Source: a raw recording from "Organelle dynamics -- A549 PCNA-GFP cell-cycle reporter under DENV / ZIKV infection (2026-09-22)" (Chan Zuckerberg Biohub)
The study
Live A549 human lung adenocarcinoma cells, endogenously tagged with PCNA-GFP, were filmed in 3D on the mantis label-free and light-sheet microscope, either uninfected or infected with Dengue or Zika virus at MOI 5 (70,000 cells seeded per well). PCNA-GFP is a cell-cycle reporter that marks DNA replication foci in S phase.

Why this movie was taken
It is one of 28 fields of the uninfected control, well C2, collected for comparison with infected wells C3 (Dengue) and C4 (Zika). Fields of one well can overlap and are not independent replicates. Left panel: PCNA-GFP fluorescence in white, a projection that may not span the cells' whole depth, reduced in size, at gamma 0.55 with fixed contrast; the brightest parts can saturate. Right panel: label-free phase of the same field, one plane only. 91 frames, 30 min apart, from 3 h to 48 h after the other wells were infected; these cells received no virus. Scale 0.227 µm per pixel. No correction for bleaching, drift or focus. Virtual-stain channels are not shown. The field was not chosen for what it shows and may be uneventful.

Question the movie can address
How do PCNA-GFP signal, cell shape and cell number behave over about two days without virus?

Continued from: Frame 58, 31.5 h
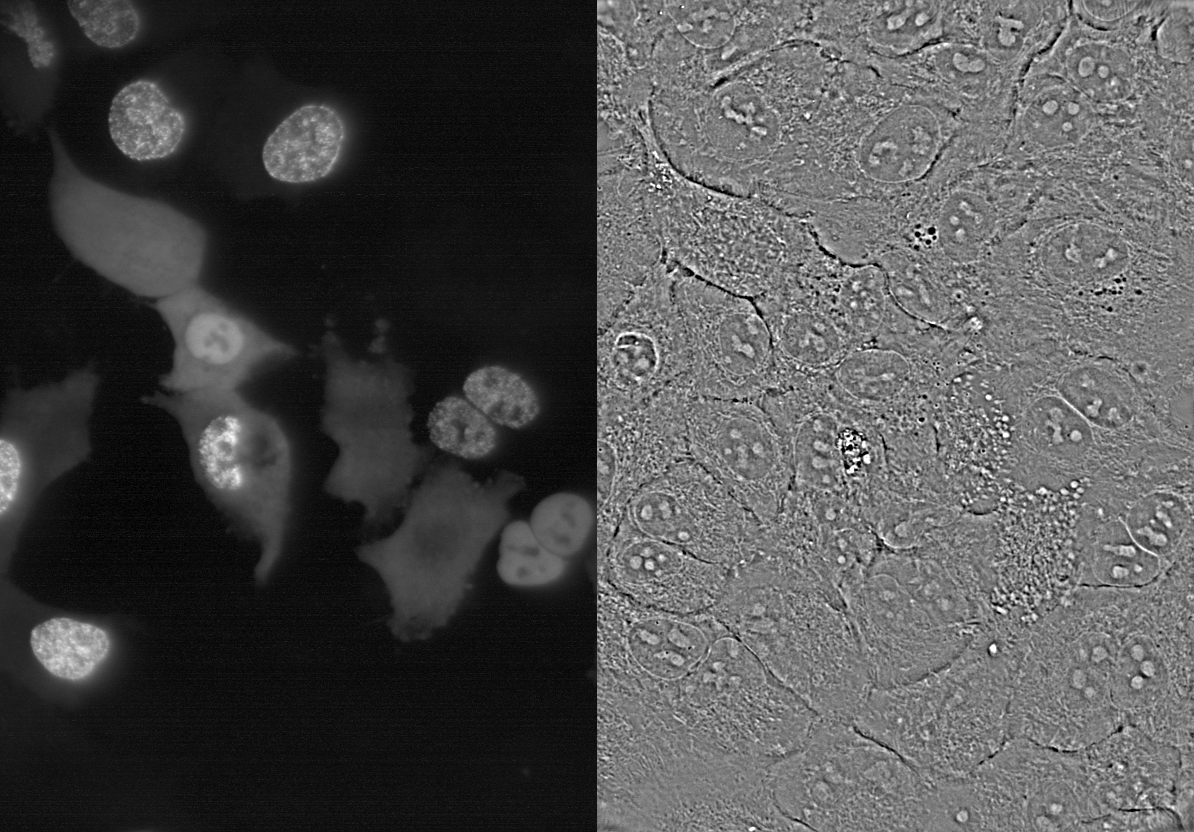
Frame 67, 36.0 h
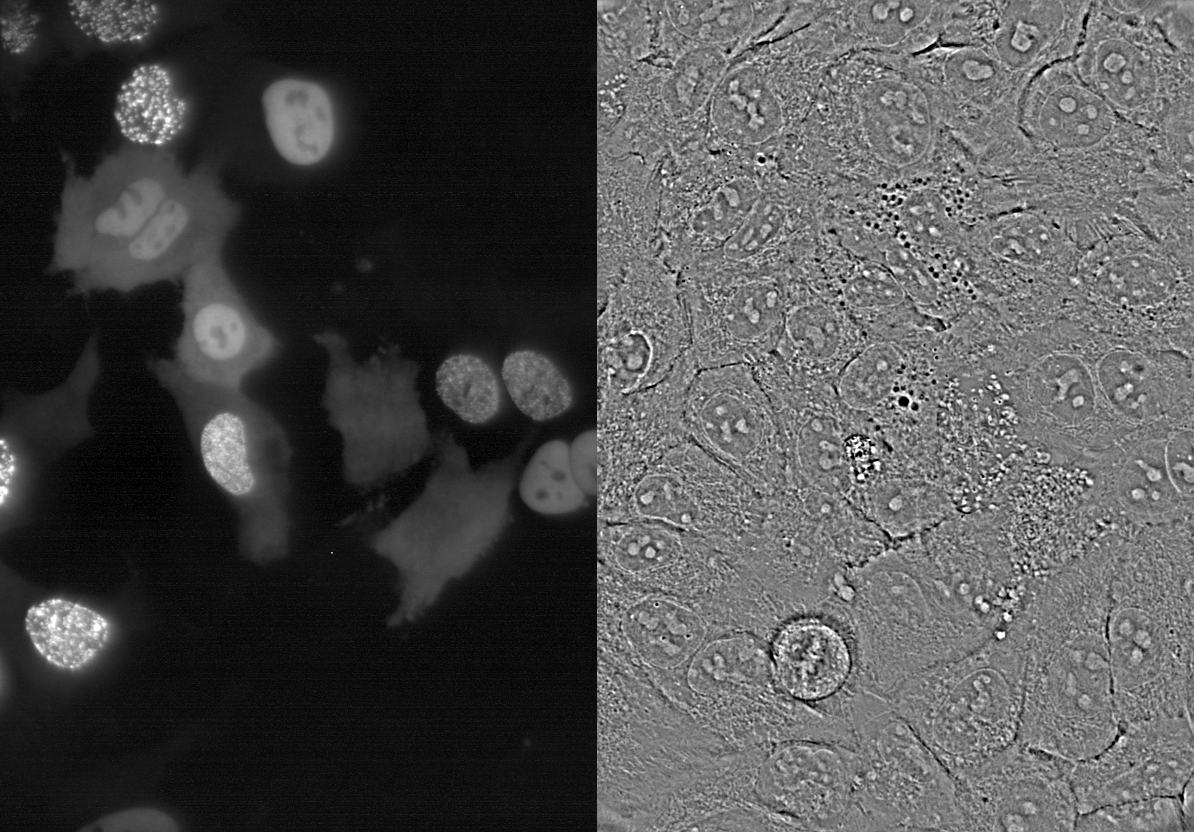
The left-hand cell that contracted at 31.5 h did go through mitosis, confirming its short G2: it rounded on retraction fibres by 32 h, when two dark bars, probably separated anaphase chromosomes, lay on either side of a PCNA-filled middle. By 32.5 h a dark cleft ran between two cell bodies, and by 33 h PCNA was collecting in two daughter nuclei, now smooth and probably in G1. The daughters have since pressed together and the boundary is hard to see, but the cleft suggests that cytokinesis succeeded.

The right-hand upper sister finished replicating. Its PCNA condensed into bright, coarse foci by 34.5–35 h, then turned smooth by 35.5 h as the clamps unloaded, probably marking G2 after an S phase of about 14.5 hours. The other sister now has coarse foci, fitting late S, 17.5 hours after it began. The lower-left nucleus also has coarser foci.

The vesicle-bearing daughter replicates while its sister remains smooth 18.5 hours after division, so their G1 lengths differ by at least five hours. The first paired nuclei have moved apart but keep matching foci. The apparently anucleate pieces persist, still spread.

Among cells without clear GFP, a large one rounded on long retraction fibres at 33.5 h and was two by 34 h, and another rounded by 34 h and divided by 35 h; a third is now rounded with condensed chromosomes.

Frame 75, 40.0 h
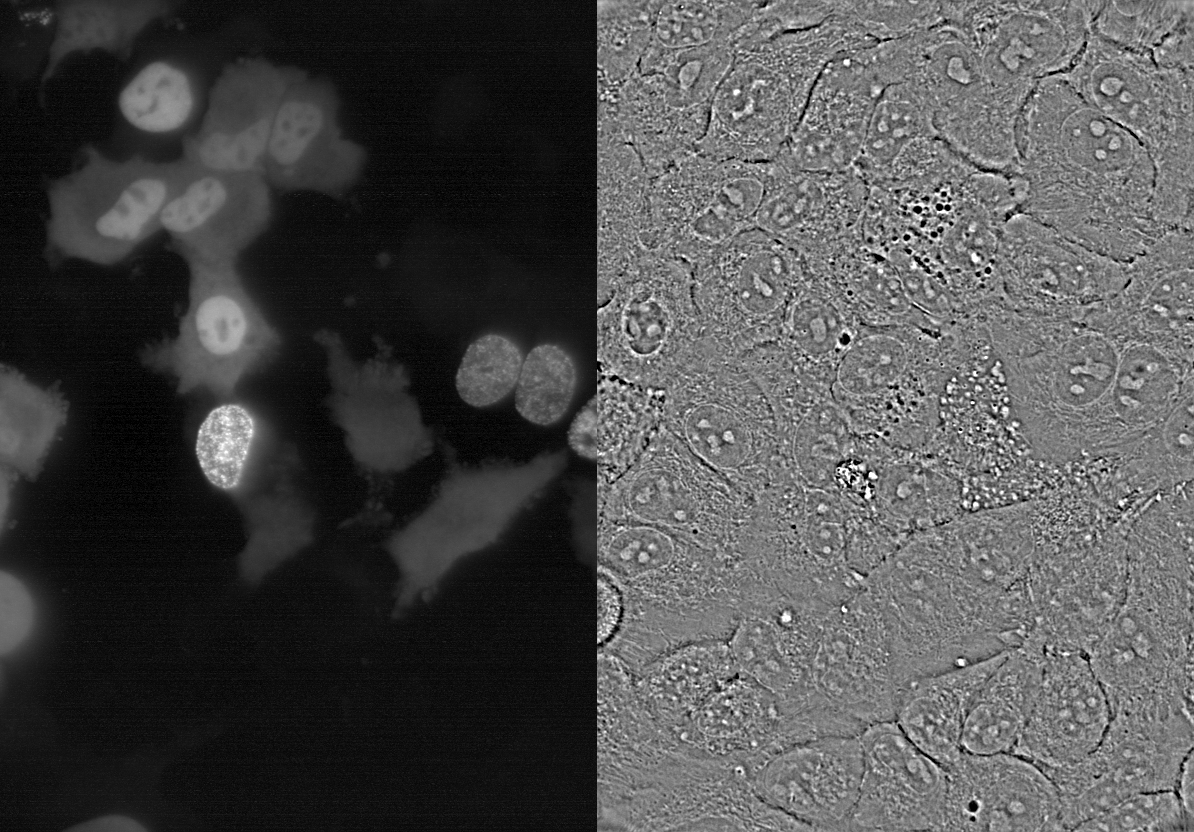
A wave of labelled cells has left S phase, and several moved quickly through G2 into mitosis. The right-hand upper sister rounded by 37.5 h, split by 38 h and now appears as two flat cells with dim, smooth nuclear PCNA, giving a G2 of about 2 hours. Its sister lost its foci by 37 h, after about 18.5 hours of S, but remains flat 3 hours later, probably still in G2.

The lower-left nucleus dwindled to scattered coarse foci at 37.5 h and was smooth by 38 h. PCNA then filled its cell by 39.5 h, and it is now rounded at the field edge. Its S phase lasted about 11 hours, much shorter than others here. Its left-edge sister matched it: foci were gone by 37 h, again about 11 hours of S, PCNA filled the cell at 39 h and it has probably divided. These two have stayed nearly in step since birth.

At the right edge, one nucleus of the second abnormal pair gained foci at 37.5 h, a G1 of about 11 hours; its partner is mostly out of view, so synchrony cannot be judged.

The left-hand daughters show a notch between their cell bodies, confirming cleavage. The vesicle-bearing daughter has brighter foci and rim signal, fitting mid S, while its sister stays smooth 22.5 hours after division. Several unlabelled cells also divided as the sheet fills.

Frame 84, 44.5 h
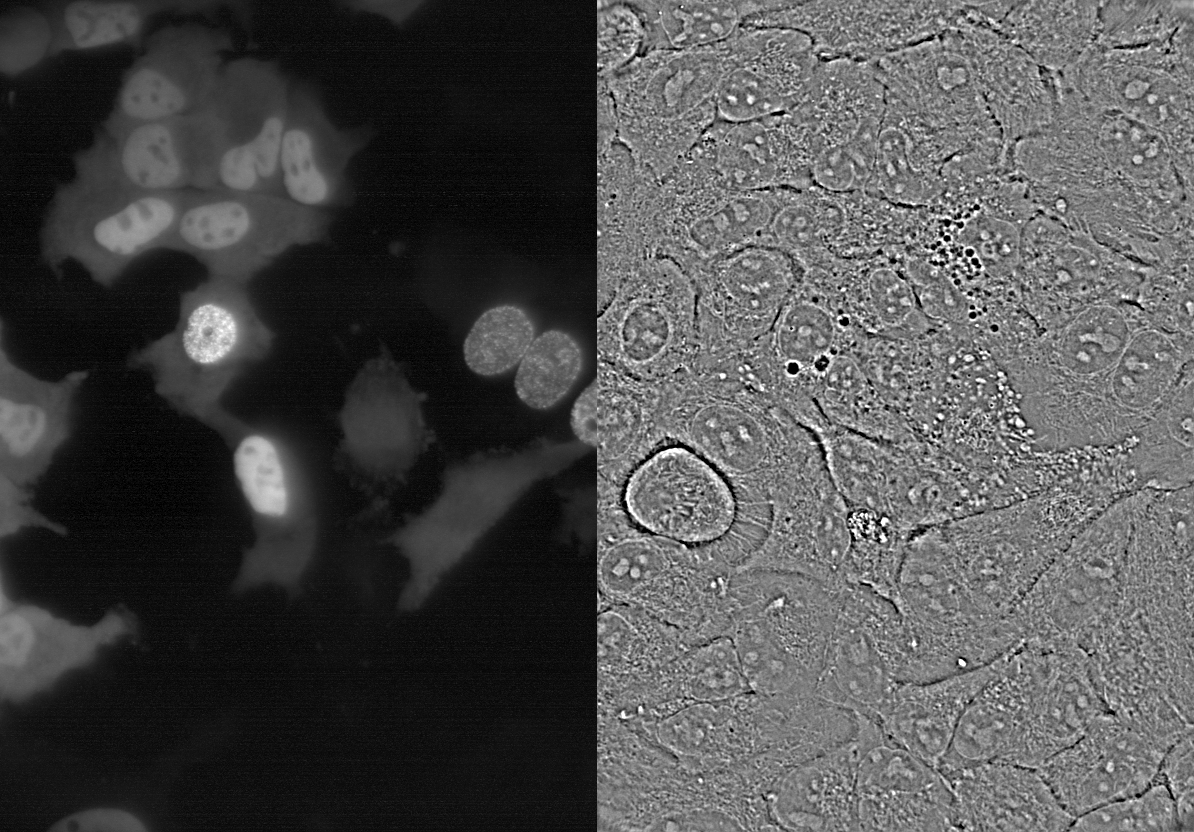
The sister that had stayed smooth finally started DNA replication, while the vesicle-bearing daughter finished it. PCNA went from smooth at 40 h to bright foci around a dark nucleolus at 40.5 h, ending a G1 of about 23 hours, roughly ten longer than its sibling's. The vesicle-bearing daughter's fine foci and rim signal coarsened into sparse, bright spots by 43 h, then became smooth with dark nucleoli by 44 h as clamps unloaded, giving an S phase of about 13 hours and probable entry into G2.

The left-hand upper sister was indeed in G2: it rounded by 40.5 h, was dividing by 41.5 h and became two flat cells with dim, smooth nuclei. Its G2 lasted about 3.5 hours, against about 2 in its sister. The lower-left cell re-spread by 41 h.

The two adjacent nuclei on the right still show matching foci. One nucleus-free piece has drawn in its margins, but both persist. An unlabelled droplet-bearing cell apparently divided around 43 h, and a large one, roughly 22 µm across, has rounded on retraction fibres.

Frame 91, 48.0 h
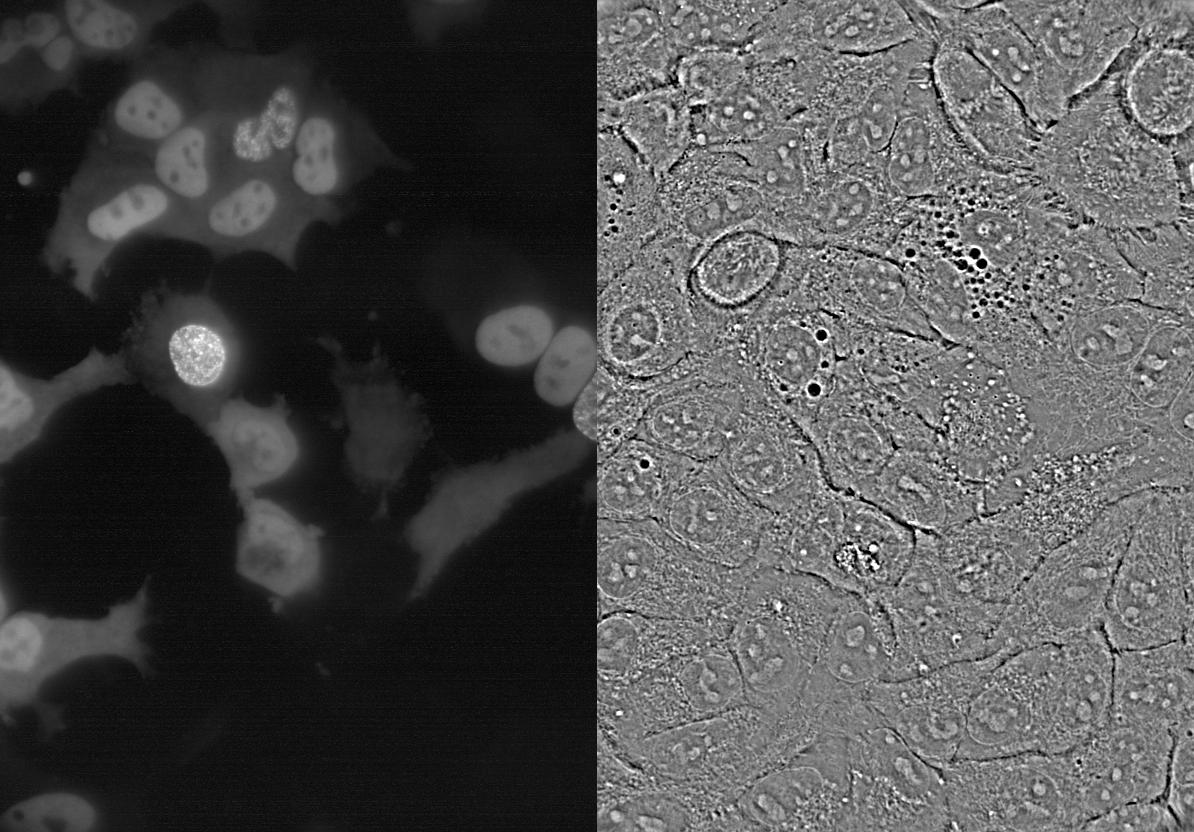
The vesicle-bearing daughter has completed a full cycle. Its nucleus was still intact at 45 h, but PCNA filled the rounded cell by 45.5 h after envelope breakdown, and two daughters had formed by 46 h. That confirms its G2, of about 1.5 h, and gives a birth-to-division time of about 28.5 h. Its vesicles again went mostly to one daughter, where they leave a gap in the PCNA. Its sister still replicates, with dense fine foci after at least seven hours.

The adjacent right-hand nuclei lost their foci together, nearly all by 46.5 h and completely by 47 h, probably entering G2; this further supports a shared cytoplasm. Their S phase of about 21.5 hours is the longest seen here, in line with the fewer active replication sites and longer early S of newly tetraploid cells elsewhere (PMC8986533). A lobed nucleus in the upper cluster, probably born at 38 h, gained foci by 47.5 h, probably starting S, while its neighbours stay smooth.

Both nucleus-free pieces persist. The shrinking one lost nearly half its PCNA signal after 42 h while the other lost about an eighth, so bleaching alone is unlikely; protein loss without new transcription is possible, as is a change in thickness. The large unlabelled cell divided by 45 h, and others are rounded now, so proliferation continues despite crowding.

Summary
PCNA clamps DNA polymerases at replication forks, so its foci mark S phase. Early fine grain gives way to rim signal, then sparse coarse foci over late-replicating DNA. Clamp unloading leaves smooth nuclei in G2; PCNA fills the cell after nuclear-envelope breakdown and re-enters daughter nuclei.

Labelled cells ran this sequence out of step throughout. Five nuclei replicated at 3 h, and several cells divided between 12 and 18 h. Where both ends were seen, S phase lasted about 11–18.5 h, except about 21.5 h in the first paired nuclei; G2 lasted about 1–3.5 h and G1 about 5–23 h. The vesicle-bearing daughter completed a cycle from 17.5 to 46 h, about 28.5 h.

Two divisions, at about 17.5 and 26.5 h, probably left paired nuclei beside nucleus-free cytoplasm. Another wave left S and divided between 35.5 and 41.5 h. Migration, spreading and division turned a gapped sheet into a crowded one by 48 h, with cells still entering S and mitosis.

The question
The movie answers this partly. PCNA behaviour is clear: granular at 3 h, cell-wide in mitosis at 16.5 h, coarse by 36 h in late-S nuclei, and mostly smooth in the upper cluster at 48 h. Shape is also clear: flat cells round on retraction fibres, divide and re-spread (16.5 and 36 h), while the sheet fills its gaps (3 versus 48 h). Cell number rises and divisions contribute, but no count was made, and migration across field edges prevents a growth rate. Death looked rare. Only a subset carries clear GFP, projection and bleaching limit intensity comparisons, and one field cannot represent the well or show any viral effect.

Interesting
1. Two uninfected cells probably formed binucleate cells plus anucleate cytoplasts. The first pair entered S within about half an hour and lost foci together by 47 h, supporting shared cytoplasm; its long S fits the slowed early S of new tetraploid cells elsewhere (PMC8986533). In the second pair only one nucleus could be followed into S, at 37.5 h. Confidence is moderate; a thin membrane could be missed. This could reflect unbalanced cortical contraction, the tag or light stress. Membrane and DNA labels in full 3D, plus untagged and low-light controls, would test it.

2. Sisters born at 17.5 h had G1 lengths of about 13 and 23 h; the vesicle-rich one was faster. Sisters born at 12 h instead kept step: G1 of about 14 and 15 h, S of about 11 h each, mitosis within half an hour or so. The differences are well supported, but a role for vesicles is a guess. Unequal p21 or CDK2 activity could explain the discordant pair. Many sister pairs with a CDK2 sensor, p21 reporter and vesicle dye would test this.

3. The probable cytoplasts kept PCNA for about 21 and 30 h, suggesting stable protein, though the older one dimmed by nearly half in the last six hours. Confidence is low, because severance is unproven and surviving mRNA could supply more. Cycloheximide chase, bleaching controls and deliberately enucleated cells would help.

